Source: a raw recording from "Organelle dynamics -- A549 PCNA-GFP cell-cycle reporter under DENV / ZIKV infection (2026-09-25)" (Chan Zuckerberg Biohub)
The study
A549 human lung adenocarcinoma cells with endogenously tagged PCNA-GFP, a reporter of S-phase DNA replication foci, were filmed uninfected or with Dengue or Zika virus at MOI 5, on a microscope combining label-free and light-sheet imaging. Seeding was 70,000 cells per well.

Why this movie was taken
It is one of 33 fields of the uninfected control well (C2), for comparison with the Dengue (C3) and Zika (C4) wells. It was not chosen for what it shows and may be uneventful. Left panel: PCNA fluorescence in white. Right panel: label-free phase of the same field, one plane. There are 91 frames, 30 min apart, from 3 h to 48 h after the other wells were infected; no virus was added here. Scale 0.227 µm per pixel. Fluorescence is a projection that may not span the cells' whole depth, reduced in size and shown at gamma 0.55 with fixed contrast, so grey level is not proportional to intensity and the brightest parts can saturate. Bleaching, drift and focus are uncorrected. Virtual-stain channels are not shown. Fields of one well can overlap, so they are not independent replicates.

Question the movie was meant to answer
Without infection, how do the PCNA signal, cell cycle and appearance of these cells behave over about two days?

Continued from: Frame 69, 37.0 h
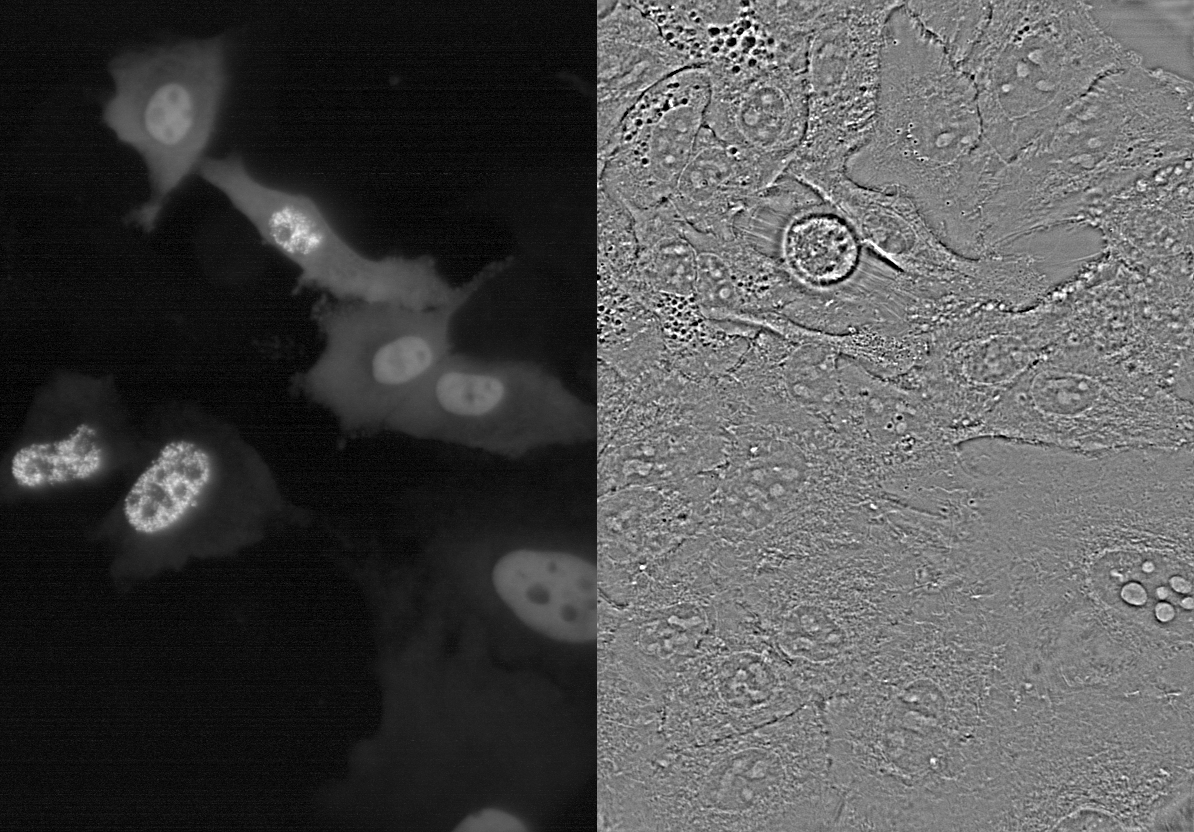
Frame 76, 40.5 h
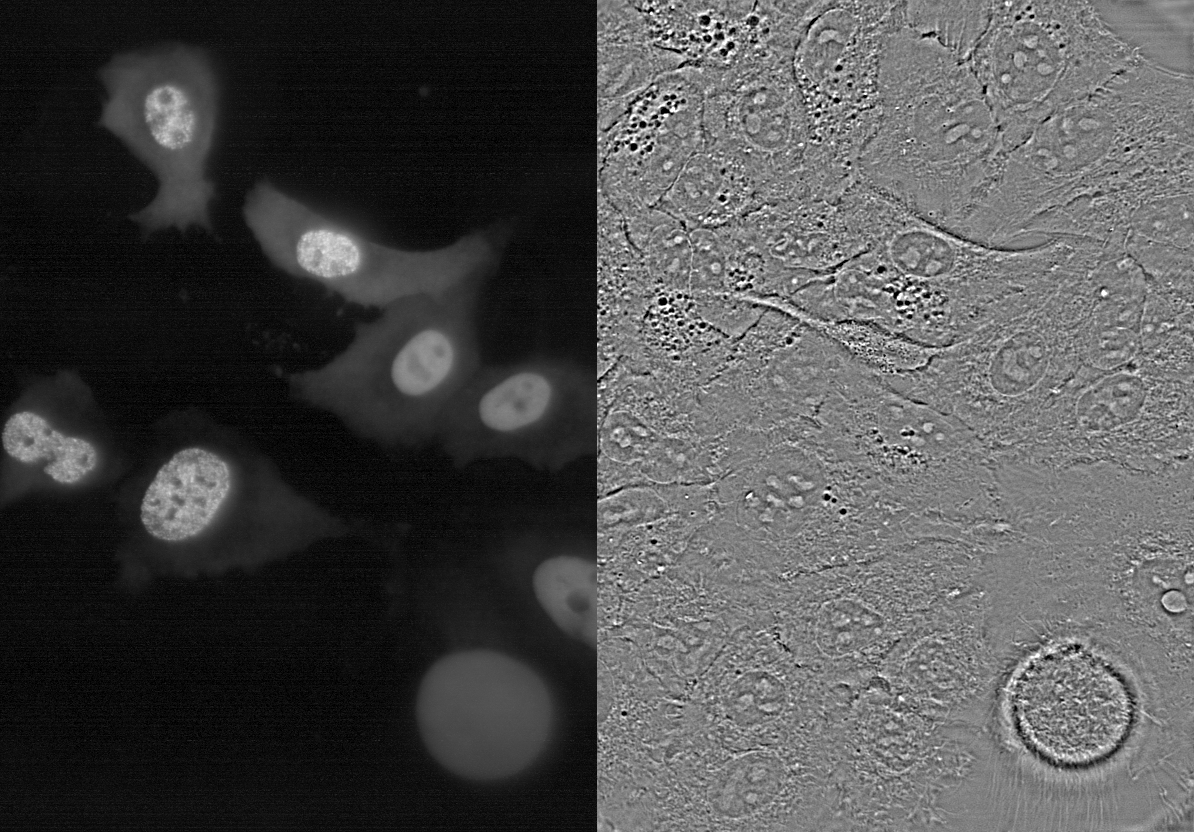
A second large labelled cell, at the lower edge, enters mitosis. At 39.0 h its lamella is still flat, and by 39.5 h it is pulling inward. By 40.0 h PCNA fills the rounding body except for a dark bar across it, most likely the metaphase chromosomes seen edge-on, so its envelope has opened. It is a sphere ringed by retraction fibres at 40.5 h. It may be the very large cell's right daughter, since S entry near 22.5 h would fit this timing, but that cell left view. The other daughter remains diffuse at the field edge, 31 h after division.

The upper of the upper-left cell's daughters begins replicating by 39.0 h, after about 11 h of G1 and roughly 2.5 h behind its sister. In that sister and the left cell's daughters, foci blend into finer, fuller patterns, as in the previous cycle. One of these replicating nuclei narrows into two joined lobes, probably cytoskeletal deformation rather than division. The second small-nucleus cell's daughters stay diffuse in apparent G1.

The unlabelled sphere divides by 37.5 h, confirming mitosis; a respread cell there carries clustered droplets by 39.0 h. Beside the large labelled cell, another unlabelled cell contracts onto retraction fibres at 39.5 h and is two daughters by 40.0 h.

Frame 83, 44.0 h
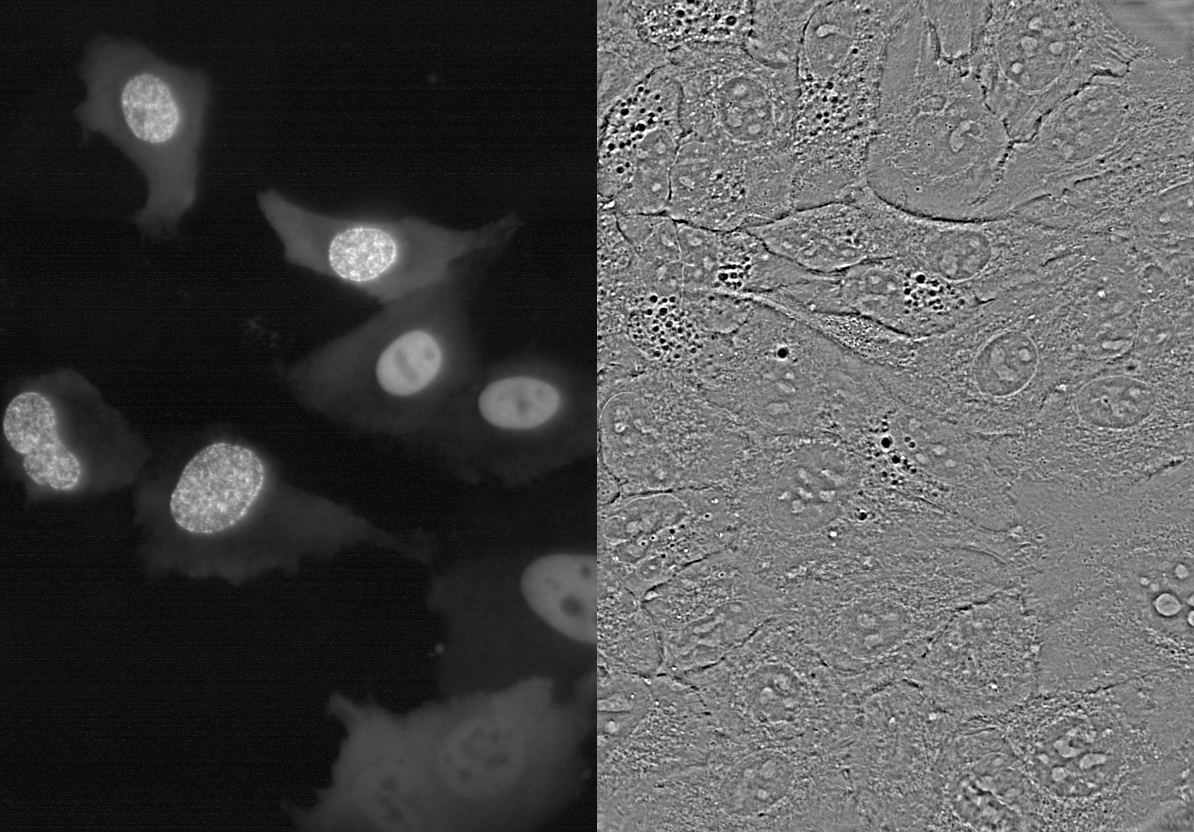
The large labelled cell leaves mitosis and probably divides in two. It is still spherical at 41.0 h, then an irregular, blebbing mass at 41.5 h, and respreads from 42.0 h. At 42.5 to 43.0 h a second rounded, PCNA-filled body lies against the first, and phase shows a dark edge between them at 43.0 h, favouring two overlapping daughters. PCNA is re-entering the first nucleus by 42.5 h, and a second nucleus is visible by 43.5 h, so the chromosomes have segregated. By 44.0 h the two lie within a nearly continuous PCNA-filled outline, so a binucleate cell after failed cleavage is not excluded.

The four replicating daughters advance through S phase. In the left cell's pair, about 8 h after onset, foci fill most nucleolar voids and mark the nuclear rim by 43.0 to 44.0 h, repeating the earlier shift probably toward mid S. The lower of the upper-left cell's daughters gains a similar rim, and its sister's voids shrink about 5 h into S. The two-lobed nucleus stays joined while replicating, further evidence against division.

The second small-nucleus cell's daughters remain diffuse 9 h after division, and the very large cell's daughter after 35 h.

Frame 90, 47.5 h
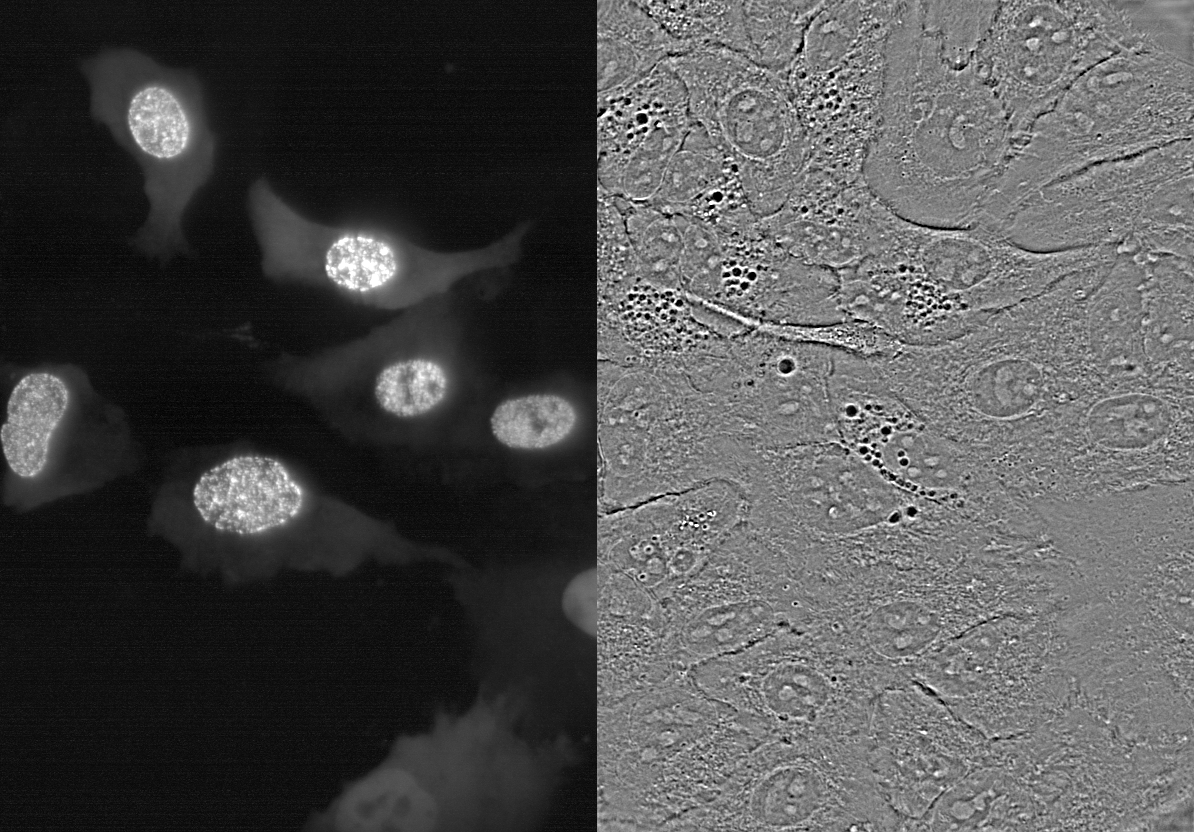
The second small-nucleus cell's daughters enter S phase, completing another G1 followed from birth. The right daughter is diffuse at 44.0 h, shows a few faint specks at 44.5 h and has bright foci on a darkened nucleoplasm by 45.0 h; its sister makes the switch between 46.0 and 46.5 h. Their G1 lasted about 10 and 11.5 h, so sisters again differ modestly although each switch is abrupt, probably as clamps load at newly fired origins.

The lower of the upper-left cell's daughters reaches a later S pattern: bright clumps grow inside and along its rim from 46.0 h, about 11 h after onset, probably as heterochromatin replicates. The left cell's larger-nucleus daughter gains similar clumps, while its sister remains finely focal. That sister's narrow waist broadens, so the two lobes now form one elongated nucleus that is still indented, confirming deformation rather than division.

In the large lower cell, two nuclei with nucleoli stay side by side through 46.0 h, but no boundary between them is resolved, so completion of cytokinesis remains probable rather than shown as they slip out of view. The very large cell's daughter remains diffuse about 38.5 h after division.

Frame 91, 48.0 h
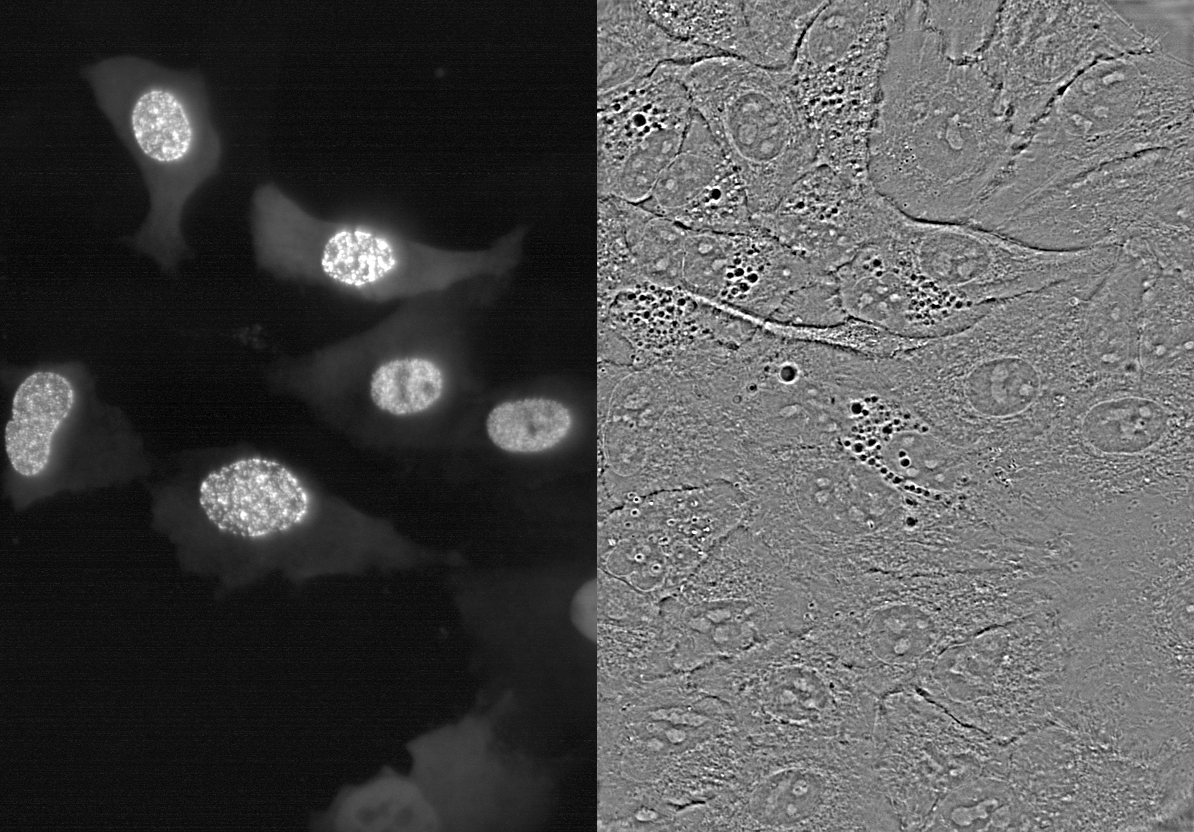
All six followed daughters are still replicating as the movie ends, so none has completed a second S phase. The lower of the upper-left cell's daughters is furthest along: about 11.5 h after onset, its PCNA forms large bright clumps, probably clustered forks in heterochromatin, though the smaller foci between them show it has not reached the sparse terminal pattern. Its sister and the left cell's larger-nucleus daughter also carry brighter clumps and a beaded rim, whereas the second small-nucleus cell's daughters keep the fine pattern of early S. The left cell's other daughter remains finely focal in its indented nucleus.

Measured from one S-phase onset to the next, these lineages cycled in about 23 to 29 h, most of the variation lying in G1. The very large cell's daughter, diffuse at the field edge 39 h after division, is the exception; quiescence or arrest is likely but unproven. Uninfected cells thus combine regular cycling with occasional prolonged non-replication.

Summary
PCNA-GFP reports replication because the clamp is soluble in G1 and G2 but concentrates where it is loaded onto DNA in S phase. All labelled cells began with diffuse nuclear PCNA. The very large cell divided between 8.0 and 9.0 h, dispersing PCNA through its cytoplasm until nuclei recovered it by 10.5 h. Four others switched abruptly into S between about 10 and 17.5 h. Their fine foci first filled the nucleoplasm, then spread to the nuclear rim and nucleolar borders, and finally, in the cells kept in view, gathered into clumps, probably as heterochromatin replicated. In the three cells followed throughout, S lasted about 12 to 15 h and G2 about 1 to 3 h, with mitosis beginning at 27.0, 29.5 and 34.0 h. Their six daughters spent about 6 to 11.5 h in G1, entered S between 36 and 46.5 h and were still replicating at 48 h. Many cells without detectable PCNA-GFP also rounded, divided and respread.

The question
The movie answers the qualitative question clearly and the quantitative one partly. Uninfected cells move PCNA from diffuse to focal to diffuse, then throughout the cell at mitosis. The frames at 10.5 h (S entry), 24.5 to 26.5 h (late S and exit), 27 to 30 h (mitosis) and 36 to 46.5 h (next S entry) show this. Onset-to-onset cycles took about 23 to 29 h. Cells stayed adherent and motile, largely filling the initial gap, and I saw no clear death of a labelled cell. However, only three labelled lineages span a cycle, many cells lack detectable reporter, others leave view, and infected wells are not shown.

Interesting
1. One daughter of the very large cell kept diffuse PCNA for 39 h, while its sister formed replication foci at 22.5 h. Its nucleus still grew from about 350 to 480 µm² between 12.5 and 35 h without losing PCNA signal. In non-transformed cells quiescence lowers PCNA, but in HeLa cells it did not (PMC5464964), so arrest with continued growth, perhaps p21-mediated in a polyploid cell, is a guess that fits better than simple quiescence. In another field of the same well, a labelled cell with a bilobed nucleus looked diffuse whenever sampled from 3 h to 39 h and had fragmented by 43 h, so non-replicating cells occur without infection. A CDK2 sensor, EdU, p21 staining and DNA content would test it.

2. Recovery of nuclear PCNA after mitosis did not predict G1 length. The left cell's daughters recovered it within an hour and entered S together after 6 h; the upper-left cell's, with nuclei only about twice as bright as cytoplasm after three hours, took 8.5 and 11 h. Yet the second small-nucleus cell's daughters reached four- to six-fold enrichment by about 3.5 h and took 10 and 11.5 h. Inherited CDK activity or cell size may matter more; the left cell's daughters also had the largest nuclei of the three pairs. Many tracked sister pairs with a CDK2 sensor and cell size would test it.

3. Clusters of large droplets are conspicuous in cells without detectable reporter from about 18 h and become more widespread later; another field of this well shows them already at 3 h. They could be lipid stores, perhaps varying between cells as well as with density or medium; their identity is uncertain. BODIPY staining with varied density and serum would test this, usefully, because dengue capsid protein accumulates on lipid droplets and infection increases their number (PMC2760139), so these pre-existing droplets are a baseline to subtract.

